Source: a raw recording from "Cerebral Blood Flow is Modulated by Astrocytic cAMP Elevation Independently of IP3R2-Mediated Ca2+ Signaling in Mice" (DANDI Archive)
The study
The authors ask whether a rise in astrocyte cAMP changes the diameter of brain blood vessels, and whether that needs calcium release through the IP3 receptor type 2 (IP3R2). A bacterial adenylyl cyclase that makes cAMP under blue light (bPAC) was expressed in mouse cortical astrocytes by AAV. IP3R2 knockouts, startle and whisker stimulation serve as comparisons.

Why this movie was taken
It is one of many recordings, not chosen for what it shows; this one is an IP3R2 wild-type, bPAC-expressing male, about 15 weeks old, awake. Somatosensory cortex is seen from above with a one-photon macroscope. Left panel: fluorescence of Pink Flamindo in astrocytes, brighter when cAMP rises; vessels are dark and single cells are not resolved. Right panel: smoothed change from the first 18 s (mid-grey none, white brighter, black dimmer; -12% to +12%). Blue light is on from 18.9 to 19.9 s; an even flash then is light leaking into the camera. The clip runs 0 to 119.2 s in 150 frames, 0.8 s apart, each averaging 4 raw frames. Blood volume, movement and bleaching also change brightness; motion and bleaching are not corrected. Scale not recorded; the view may be rotated or mirrored.

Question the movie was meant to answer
After the blue-light pulse, does brightness change over the tissue or the vessels, and if so where, when and for how long?

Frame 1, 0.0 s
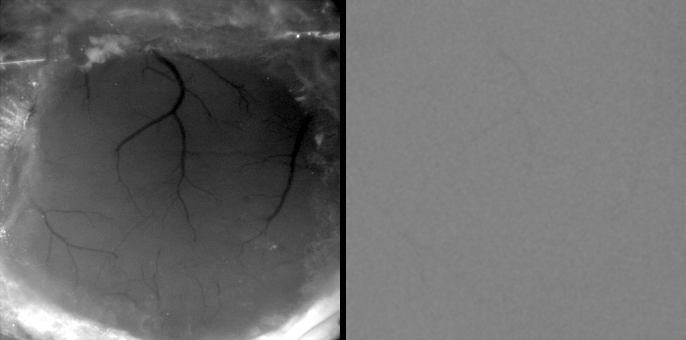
Astrocytes in this awake mouse's somatosensory cortex are at rest, before any light has driven their cAMP. Their endfeet wrap arterioles and capillaries, so they sit between neurons and blood flow. Normally, noradrenaline and other transmitters act on their G-protein-coupled receptors. Gs-coupled receptors raise cAMP, while Gq-coupled receptors release stored calcium through IP3R2, and both routes are proposed to influence vessel tone. The bPAC enzyme will bypass the receptors and make cAMP directly under blue light. This animal keeps IP3R2, so any calcium step downstream of cAMP remains available.

Pink Flamindo gives the cortex a diffuse glow, the pooled signal of many astrocytes and their fine processes. Branching surface vessels cross it as dark trees because haemoglobin absorbs light; the thick central trunk and the side trunk could be arteries or veins, which this view alone does not settle. Orientation is not recorded, so near and far here mean close to or away from the root of the central trunk. Vessel darkness also carries information about blood volume.

The change map is almost uniformly mid-grey, so astrocyte cAMP sits near its baseline average with no local hot spot. The main vessels are only very faintly darker than their average. Resting brightness does not give an absolute cAMP level.

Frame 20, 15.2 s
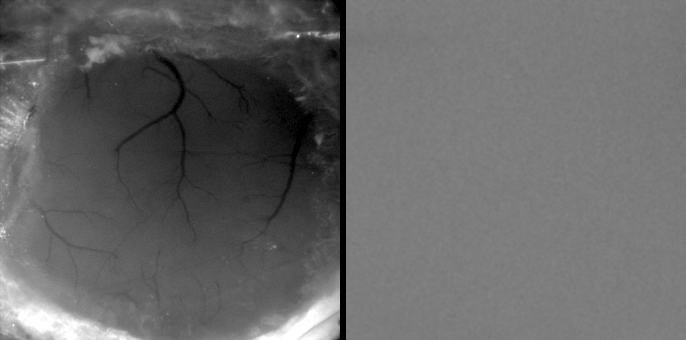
The cortex is still unstimulated, yet it goes through one clear spontaneous swing that any bPAC effect must be judged against. The tissue brightens by about 1%, peaking at 3.2-4.0 s, with the central and side trunks brightening more and turning pale; by 4.8 s it is fading. By 7-8 s the same trunks are faintly darker than average, and by 15.2 s they have merged back into a nearly flat map.

The central branches lose roughly a tenth of their total darkness at the peak without becoming wider, as a brief loss of haemoglobin would do and simple blurring would not. However, the non-cortical margins brighten as much as the cortex, one side margin by almost 3%, and the brain shifts very slightly. Movement, with a change in scattered light, therefore contributes, and much of the tissue brightening cannot be astrocyte cAMP or local blood.

The field ends about 0.3-0.5% below its starting level, through bleaching or slow drift. An effect of bPAC must outlast such swings or exceed what the margins show.

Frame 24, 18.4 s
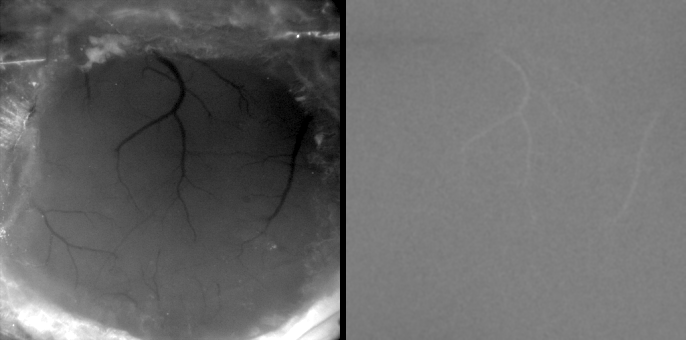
The awake cortex shows another vessel-linked fluctuation just before the blue light, so bPAC cannot have caused it. The map stays flat through 16.8 s. Within one frame, by 17.6 s, the central and side trunks and some finer branches turn faintly brighter than baseline, and they remain so at 18.4 s. The tissue between them gains about half a percent, as do the non-cortical margins, with no local hot spot that would suggest a rise in astrocyte cAMP.

Slightly less blood in these vessels would let more light through, and the two daughters of the central trunk lose about 6-8% of their total darkness without widening. The onset is abrupt, though, the margins take part, and a faint dark band appears along the near margin at 18.4 s, so movement of the brain beneath the window contributes. A passing loss of venous blood during a small movement would fit both, but movement of the animal was not recorded here. Any vessel response after the pulse will start from this slightly raised level.

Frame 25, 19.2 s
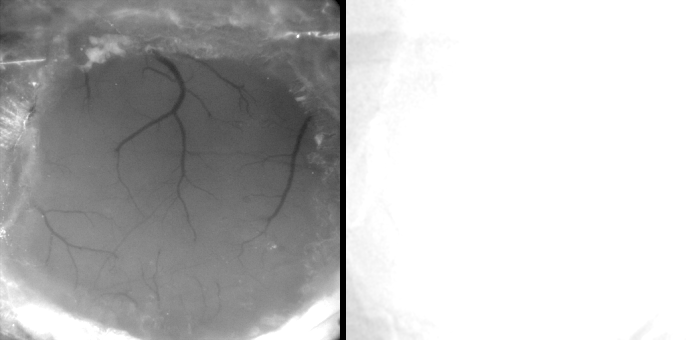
Blue light is now reaching the astrocytes and should be switching on bPAC, whose flavin-based light sensor drives its cyclase to convert ATP into cAMP. This step is expected rather than seen: the whole window jumps by roughly 16% within one frame and the change map saturates, as blue light leaking into the camera would do, so this frame cannot report Pink Flamindo. The near margin rises by about the same fraction as the cortex, which does not suggest an astrocyte response.

The vessels keep their courses, with no obvious change in width. They gain less light than the tissue around them, so blood also absorbs some of the leaking light, and several fine branches stand out more clearly, as expected because haemoglobin absorbs blue light strongly.

In neurons, bPAC-driven cAMP currents peak about 1 s after a brief flash and decay with a half-time near 10 s [PMC8522238], so cAMP could rise fast here and keep building or persist after the light. The first clean test comes once the leak is gone.

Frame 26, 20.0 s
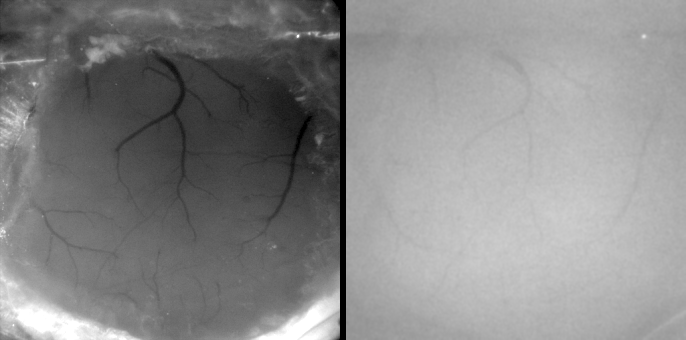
With the blue light just ending, the cortex already carries more signal than its surroundings, the first hint of newly made astrocyte cAMP. The saturated flash has collapsed within one frame to a rise of a few percent over the whole field. Most of this is the tail of the leaking light: what will not be Pink Flamindo is spread like the flash itself and rises about 3% at the non-cortical near margin. The cortex rises further, by 4.7% near the trunk root and over 6% in the far half, so it holds an excess of roughly 1.5-3%. Newly made cAMP could supply it, although a brief light-induced change in tissue fluorescence is not excluded from one frame.

The central and side trunks and some branches have switched from slightly paler than the tissue before the pulse to slightly darker. Their blood contains no sensor, so brightening astrocytes around them would produce this contrast without any added blood, and blood also took up less of the leaking light. No widening is evident. A cAMP response should persist or grow within the cortex while the margin settles.

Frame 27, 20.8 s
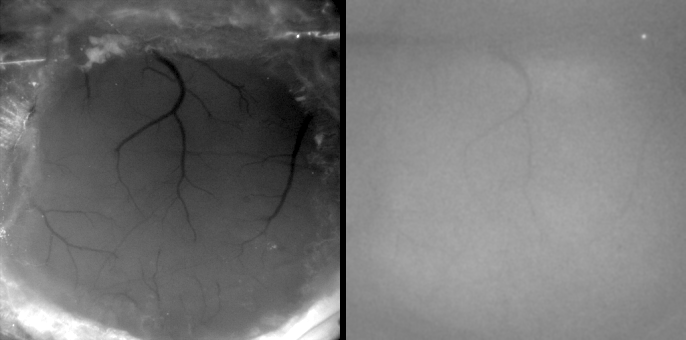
The cortex now holds a clear excess over its surroundings, the first pattern that a rise in astrocyte cAMP can explain without the light leak. In 0.8 s the near margin has fallen to baseline, while the cortex stays about 2% above it near the trunk root and 3% in the far half. The total is still falling because the leak has gone, but the cortical excess over the margin has not fallen; it matches or slightly exceeds that of the previous frame. Widespread bPAC could raise Pink Flamindo this quickly. A longer-lived light effect on the tissue remains possible until its duration is known.

The rise is broad, with a faintly brighter patch beside the upper central trunk, perhaps from uneven expression or light delivery. The central trunk and its branches stay slightly darker than the tissue, as sensor-free blood within brightening tissue should, while the side trunk stands out less than before. No widening is visible, so dilation cannot be claimed. The dark band at the near margin has returned, so slight movement also remains possible.

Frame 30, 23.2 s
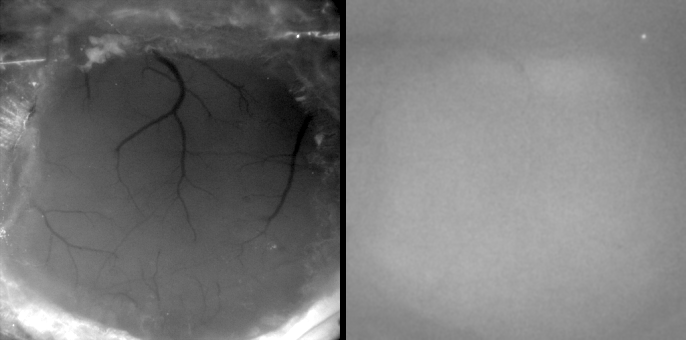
The astrocytes probably hold a real rise in cAMP, because the cortical excess persists instead of fading with the light. Between 20.8 and 23.2 s the cortex goes from about 2-3% to roughly 2.5-4% above baseline, but the near margin rises by about half a percent too. Relative to it, the excess grows by only 0.2-0.3%, so most of the apparent climb is a shared optical or movement change and not new cAMP. The response was therefore nearly complete within the first second or so after the light, as expected from fast bPAC synthesis, with at most a small further gain. A fading light artefact should have shrunk. The excess is widespread, with a slightly brighter patch beside the upper central trunk, perhaps reflecting uneven expression or light delivery.

The vessels lose part of their relative darkness: the central and side trunks fade into the map by 23.2 s, leaving only a trace near the root of the central trunk. This happens as the whole field brightens, so it resembles the small swings before the pulse. Their widths show no clear change, so neither dilation nor constriction of the trunks is established.

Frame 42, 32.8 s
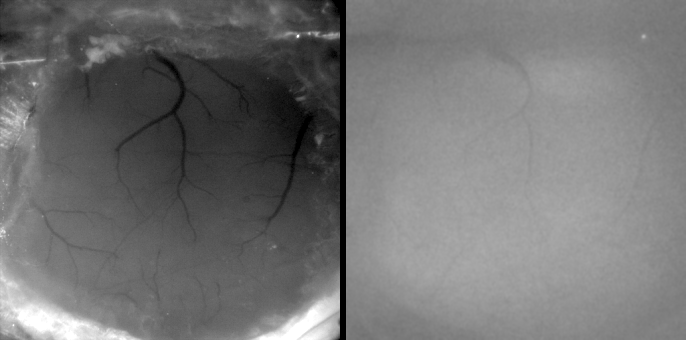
The astrocytes probably hold their raised cAMP on a plateau, now about 13 s after the blue light ended. Relative to the near margin, the cortex stays about 2% brighter close to the trunk root and 3% in the far half from 24 to 32.8 s. Continued bPAC synthesis balanced by phosphodiesterase breakdown could produce it. Pink Flamindo derives from mApple, whose relative R-GECO1 is photoactivated by blue light but relaxes in about a second [PMC3586699], and blue light alone barely changed Pink Flamindo in HeLa cells [PMC5544736]; a direct light effect is thus an unlikely cause of so long a plateau, though not tested here.

A swing crosses the plateau. Around 28.8 s the cortex reaches 3.6-4.3%, the near margin 1.6%, and the trunks turn pale, losing about a tenth of their darkness; by 32.0 s all have reversed. This is a shared movement or blood-volume event, not extra cAMP. The large branches keep their width. A fine forked tree in the far half is on average about a fifth darker than before the pulse, more than other fine branches, so slight dilation there is possible, although brighter tissue also raises its contrast.

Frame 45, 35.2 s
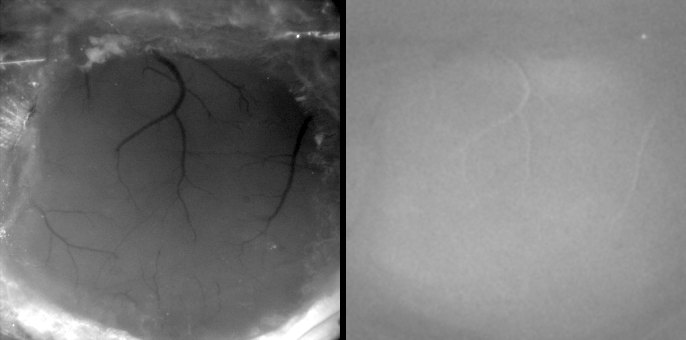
The large vessels swing again while the astrocytes keep their probable cAMP rise, about 15 s after the blue light. The cortex brightens from roughly 2-3% to 3-4% above baseline between 33.6 and 35.2 s, but the near margin gains about as much, so the cortical excess is unchanged and cAMP has neither risen nor fallen.

The central trunk starts darker than the tissue. By 33.6 s its darkness is fading; by 34.4 s both trunks and the central daughter branches are pale, and at 35.2 s the trunks stand out more. The central tree loses about a tenth of its total darkness without becoming wider, as less blood would produce and simple blurring would not. That is opposite to what dilation should give.

The change resembles the pre-pulse swings, so a spontaneous event is probable. In other work, locomotion begins with a fast fall in haemoglobin in large draining veins [PMC11931294]; a movement of the mouse could likewise empty these vessels briefly while also changing the light scattered across the field. The dark band at the near margin weakens meanwhile, which supports movement. No vessel shows clear narrowing.

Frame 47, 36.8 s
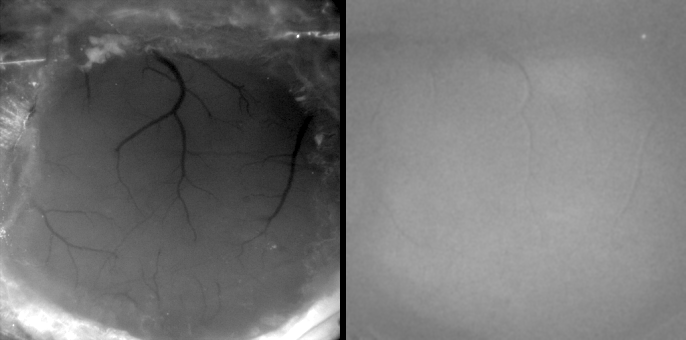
The large vessels regain their darkness, ending the swing, and a small standing displacement of the brain becomes visible along their edges. The central trunk was a single pale line at 35.2 s. By 36.0 s its daughter branch had faded and a dark rim had appeared along the outer side of the upper bend, and by 36.8 s the trunk shows a thin dark edge with a faint pale edge beside it. The side trunk also turns from pale to a thin, partly dark outline. Dilation should darken both edges and constriction brighten both, whereas opposite edges fit sideways displacement. That displacement is only about a fiftieth of the daughter branch's width and has built up gradually since the pulse, so it cannot by itself explain the loss of paleness; returning haemoglobin probably does. The dark band at the near margin strengthens at the same time.

The astrocytes keep their probable cAMP rise: about 17 s after the pulse, Pink Flamindo is roughly 2-3% above baseline. The fall of about 0.8% since 35.2 s is matched by the near margin, so it does not report cAMP breakdown.

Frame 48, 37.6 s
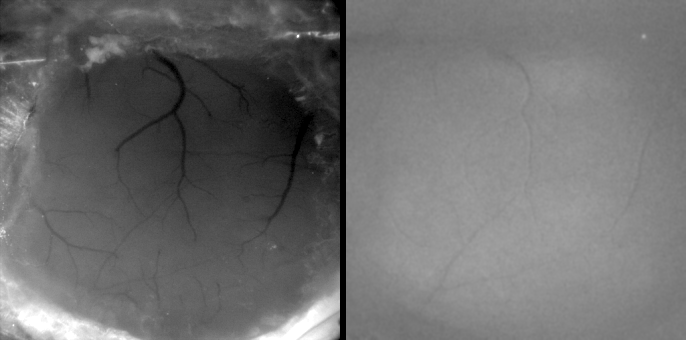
A fine forked tree of surface vessels fills with blood, a local vascular change that neither brain shift nor the trunks' swings explain. Within 0.8 s, a thin vessel running obliquely from near the lower fork of the central trunk to the far margin darkens along its length, together with a finer branch that joins it near that margin. The total darkness of each becomes about 1.7-1.8 times its pre-pulse value, while other fine vessels change by less than a tenth. Each darkens as a single line, as added haemoglobin or widening would produce, whereas displacement should give paired edges and sharper focus should affect other fine vessels too.

The two limbs converge on a stem at the far margin and cross the drainage territory of the central trunk, so they may be pial arterioles dilating, although their identity is unconfirmed. The onset, about 18 s after the pulse, is abrupt, so arousal or movement is as plausible as bPAC-driven cAMP.

The cortex dims to about 1-2% above baseline, but the margins dim nearly as much, so added blood in the tissue can account for only part of it. The trunks keep thin dark outlines from the standing displacement.

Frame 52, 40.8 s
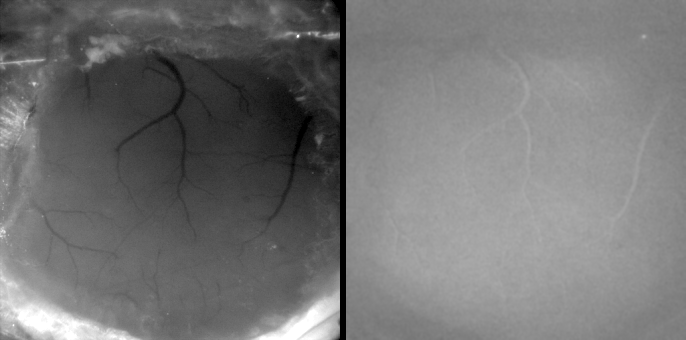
A brief filling of the fine forked tree peaks and ends, and the larger trunks then hold less blood. The oblique vessel and the finer branch joining it reach more than twice their pre-pulse darkness at 38.4 s, fall to about 1.4 times by 39.2 s, and are near their earlier level by 40.0 s. At that moment the central trunk, its daughter branches, the side trunk and a smaller tree near the opposite margin turn pale as single lines, and the main trunks stay so at 40.8 s, about a tenth less dark but no wider.

The separate timing suggests two vessel classes, perhaps arterioles dilating briefly and veins emptying afterwards. An arousal- or movement-linked event fits this better than a sustained cAMP effect, although the collapse within about a second is fast for arterial tone.

The cortex bottoms out at 38.4-39.2 s and recovers to about 2-3% above baseline. The margins dip and recover too; beyond them, the cortex loses and regains about half a percent, which blood absorption could explain. Its excess returns to the level before the dip, so the astrocytes' probable cAMP rise persists about 21 s after the pulse.

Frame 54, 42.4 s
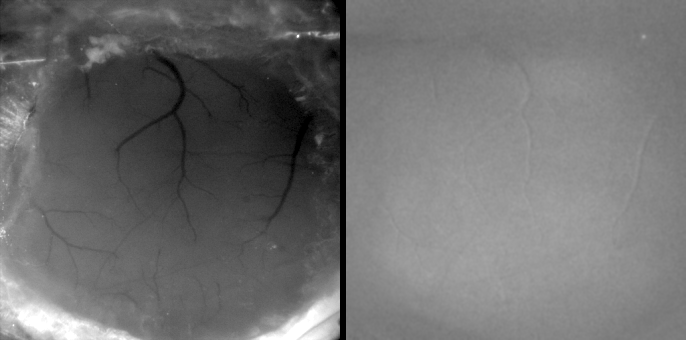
The large vessels lose their paleness and probably refill, completing another spontaneous swing. At 40.8 s the central and side trunks were pale single lines. By 41.6 s the outer side of the central trunk's upper bend has gained a dark edge, and by 42.4 s a faint pale edge lies beside a dark one along much of that trunk, while the side trunk thins to a narrow pale line. The near-margin dark band strengthens as well. The same sequence ran from 35.2 to 36.8 s. The brain is displaced by a tiny fraction of a vessel's width, enough to give the paired edges, but it moves too little in this interval to account for the return of darkness at the vessel centres. Small movements and brief blood-volume changes therefore seem to occur together. The fine forked tree darkens again only faintly.

The astrocytes probably still hold raised cAMP: Pink Flamindo stays about 1-2.5% above baseline some 22 s after the pulse, least near the trunk root. Much of its dimming is shared by the near margin, so it need not mean cAMP breakdown.

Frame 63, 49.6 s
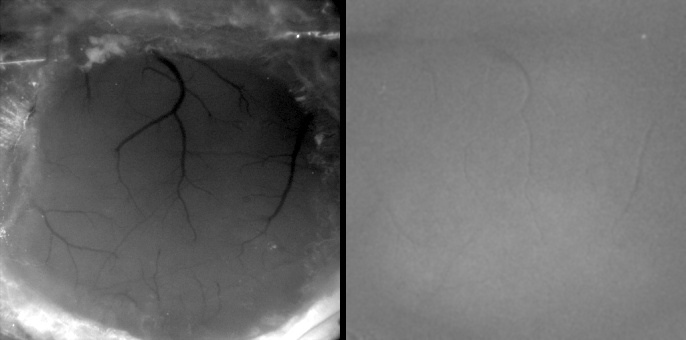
The astrocytes' probable cAMP signal is now declining, and unevenly: the half of the cortex near the trunk root loses it first. Raw Pink Flamindo swings widely here, from about 1% at 44.0 s to 2% at 46.4 s and below 1% at 49.6 s at mid-window, but the margins swing with it. Relative to the near margin, the near half falls from about 1.5% to 1%, roughly half its plateau, while the far half slips only from 3% to about 2.5%. Phosphodiesterases clearing cAMP as bPAC activity wanes would fit, and the far half may keep more bPAC activity or clear cAMP more slowly.

The large vessels repeat their cycle: paired edges until 44.8 s, pale single lines along the central trunk and daughter branch at 46.4-47.2 s, then dark edges again by 49.6 s. The brain's small displacement partly relaxes and returns in step, so movement and a brief loss of blood probably come together. The fine forked tree is faintly dark again at 49.6 s, so added blood absorption may account for some of the last dimming. No sustained change in trunk width is evident.

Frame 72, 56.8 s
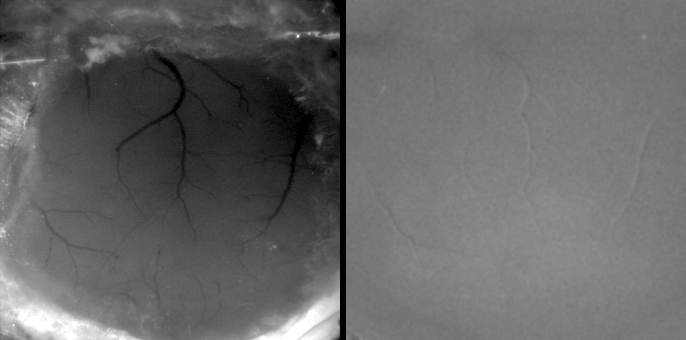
The astrocytes' probable cAMP signal continues to fade but has not run out, about 37 s after the blue light. Raw Pink Flamindo sits near baseline, from about half a percent below it near the trunk root to half a percent above it in the far half, yet the non-cortical margin has fallen about 1.3% below. A shared optical drift thus hides what remains: relative to the margin, the far half still holds about 2% of its 3% plateau and the near half somewhat under 1%. Phosphodiesterase breakdown after bPAC activity wanes could explain the loss of this excess; bleaching or illumination drift better explains the shared fall.

The fine forked tree fills a second time, peaking at 50.4 s at about 1.6-1.7 times its pre-pulse darkness and gone by 54.4 s. This repeat, weaker than the one near 38 s, supports real, transient dilation or filling of that tree.

The small tree near the side margin shows a dark edge beside a pale one, clear at 51.2, 54.4 and 56.8 s, from the standing displacement of the brain. The central and side trunks are mostly thin pale lines, giving no evidence of sustained dilation.

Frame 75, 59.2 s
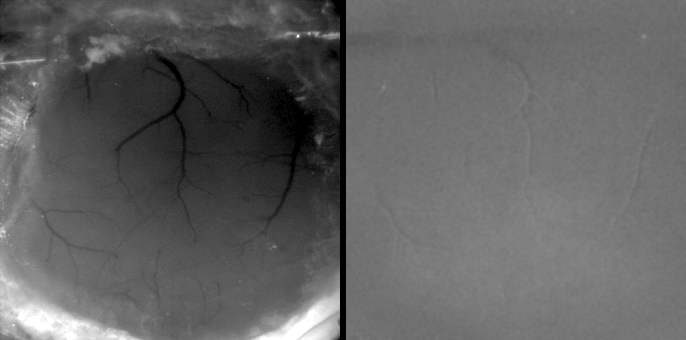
The astrocytes still carry a remnant of their probable cAMP rise in the far half of the cortex, about 39 s after the blue light. Raw Pink Flamindo slips to just below its starting level there and to about 1.3% below it near the trunk root. The near margin falls with them, to about 1.9% below baseline, so this last step of roughly half a percent is shared drift in light or bleaching and not phosphodiesterase activity. Once the margin is allowed for, the far half remains about 1.8% brighter and the near half only about half a percent, so the contrast between them is a fading response on a sinking background. Uneven expression, light delivery or cAMP clearance could make the far half last longer.

The vessels show no new response. The central and side trunks keep a pale edge beside a darker one, and the near-margin dark band strengthens from 57.6 to 59.2 s, so the small standing displacement still explains them best. Neither edge pattern nor width indicates lasting dilation or constriction, and the fine forked tree does not refill strongly.

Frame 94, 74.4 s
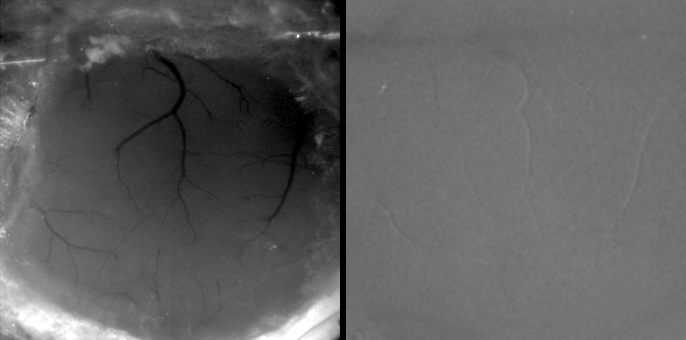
The last regional trace of the astrocytes' response disappears here, about 40-55 s after the blue light. The far half of the cortex stays brighter than the near half but loses the difference steadily, leaving a nearly uniform map about 1-1.4% below baseline by 74.4 s. Relative to the near margin, the far half falls from about 1.7% to 0.8%, while the near half is already flat at about half a percent. A fading remnant of cAMP fits, since uneven bleaching should have preserved or widened the difference. The small even offset that remains is probably different drift in cortex and margin. Drift also explains the shared fall below baseline.

The raw decline pauses between 61.6 and 67.2 s. At 64.0 and 67.2 s the central trunk, its daughter branch and finer branches are pale single lines; the daughter branch loses nearly a tenth of its darkness without widening, as a transient loss of blood would cause. The margins brighten in step, so movement or scattered light also contributes. The paleness weakens by 69.6 s, and paired edges persist at 74.4 s from the standing displacement. No lasting dilation or constriction is visible.

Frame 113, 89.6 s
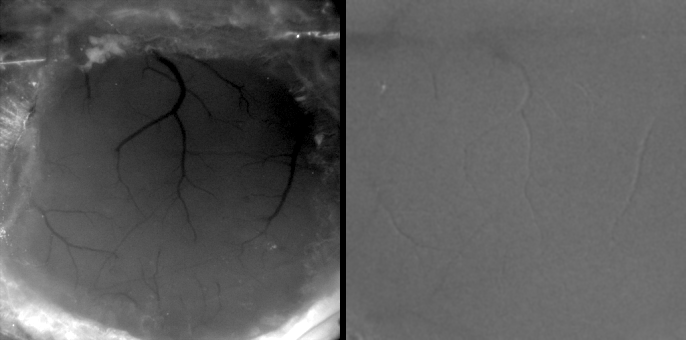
The cortex shows only spontaneous fluctuations, with no new astrocyte cAMP response visible 55-70 s after the blue light. Two similar swings occur, peaking at 78.4 and 87.2 s. In each, the central trunk, its daughter branch and the side trunk brighten as single lines, and tissue and non-cortical margins brighten together by about half a percent or more. The daughter branch loses about a tenth of its darkness without widening, as a brief loss of blood would cause, while the margins' share shows that movement or scattered light takes part. After each swing the field dims again, and by 89.6 s the tissue is about 2% and the near margin 2.4% below baseline, with paired edges on the trunks.

Fine branches look crisper at 89.6 s and the near-margin dark band strengthens, as expected when the paling ends and the brain stays slightly displaced. The fine forked tree is faintly dark once more, far less than at its earlier fillings, so its darkening is not exclusive to the time when cAMP was high. No lasting dilation or constriction is evident.

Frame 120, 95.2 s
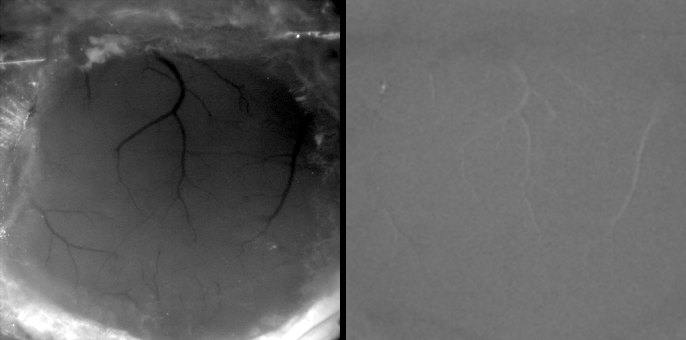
The brain makes its largest sideways displacement of the recording and then relaxes, 70-75 s after the blue light, with no sign of new astrocyte cAMP. At 92.0 s dark and pale edges are strongest along the central trunk, its daughter branch and the small tree near the side margin, and the near-margin dark band deepens. The tissue is then about 1.9% and the near margin 2.7% below baseline, so the dimming accompanies movement and is not a cortical response. Even this displacement is only a few percent of the daughter branch's width.

As the brain settles, the field recovers to about 1.1% below baseline by 95.2 s, margins included, so the recovery cannot be credited to Pink Flamindo reporting cAMP. The daughter branch looks pale on one side by 92.8 s, when displacement edges are still present, and by 95.2 s the side trunk and much of the central trunk are pale single lines as the dark band weakens. Slightly less haemoglobin may contribute, as in the earlier swings, but its paling here does not separate from movement. The faint darkness of the fine forked tree is gone by 90.4 s, and no lasting change in vessel width is evident.

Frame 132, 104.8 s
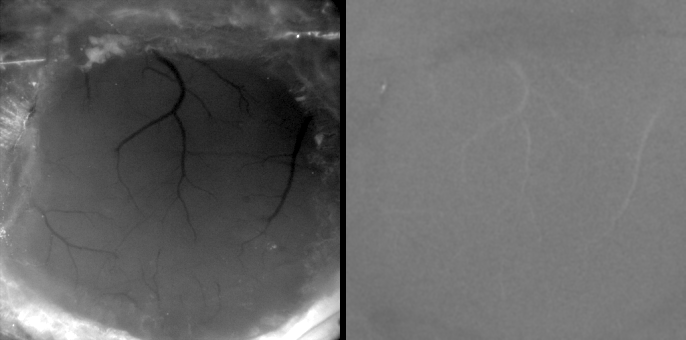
The cortex stays in its spontaneous fluctuations, 75-85 s after the blue light, with no new astrocyte cAMP rise visible. The central and side trunks remain mostly pale single lines, as they would with slightly less absorbing haemoglobin. Brief dips come near 96.8, 99.2 and 104.0 s, when the tissue dims to about 1.3% below baseline and thin dark edges show beside the central daughter branch; between them the trunks pale again. By 104.8 s the field jumps up by nearly 1% within one frame, leaving the tissue only 0.1-0.5% below baseline. The fine forked tree does not darken again, and no lasting change in width is evident.

The near margin makes the same jump, from about 1.7% to 0.6% below baseline, so movement, scattered light or illumination explains most of it, with lower blood absorption contributing at the vessels. Pink Flamindo reporting cAMP would not brighten the margin. Permanent bleaching should not reverse either, so it cannot be the only cause of the earlier fall below baseline. The small displacement of the brain is easing over the same period.

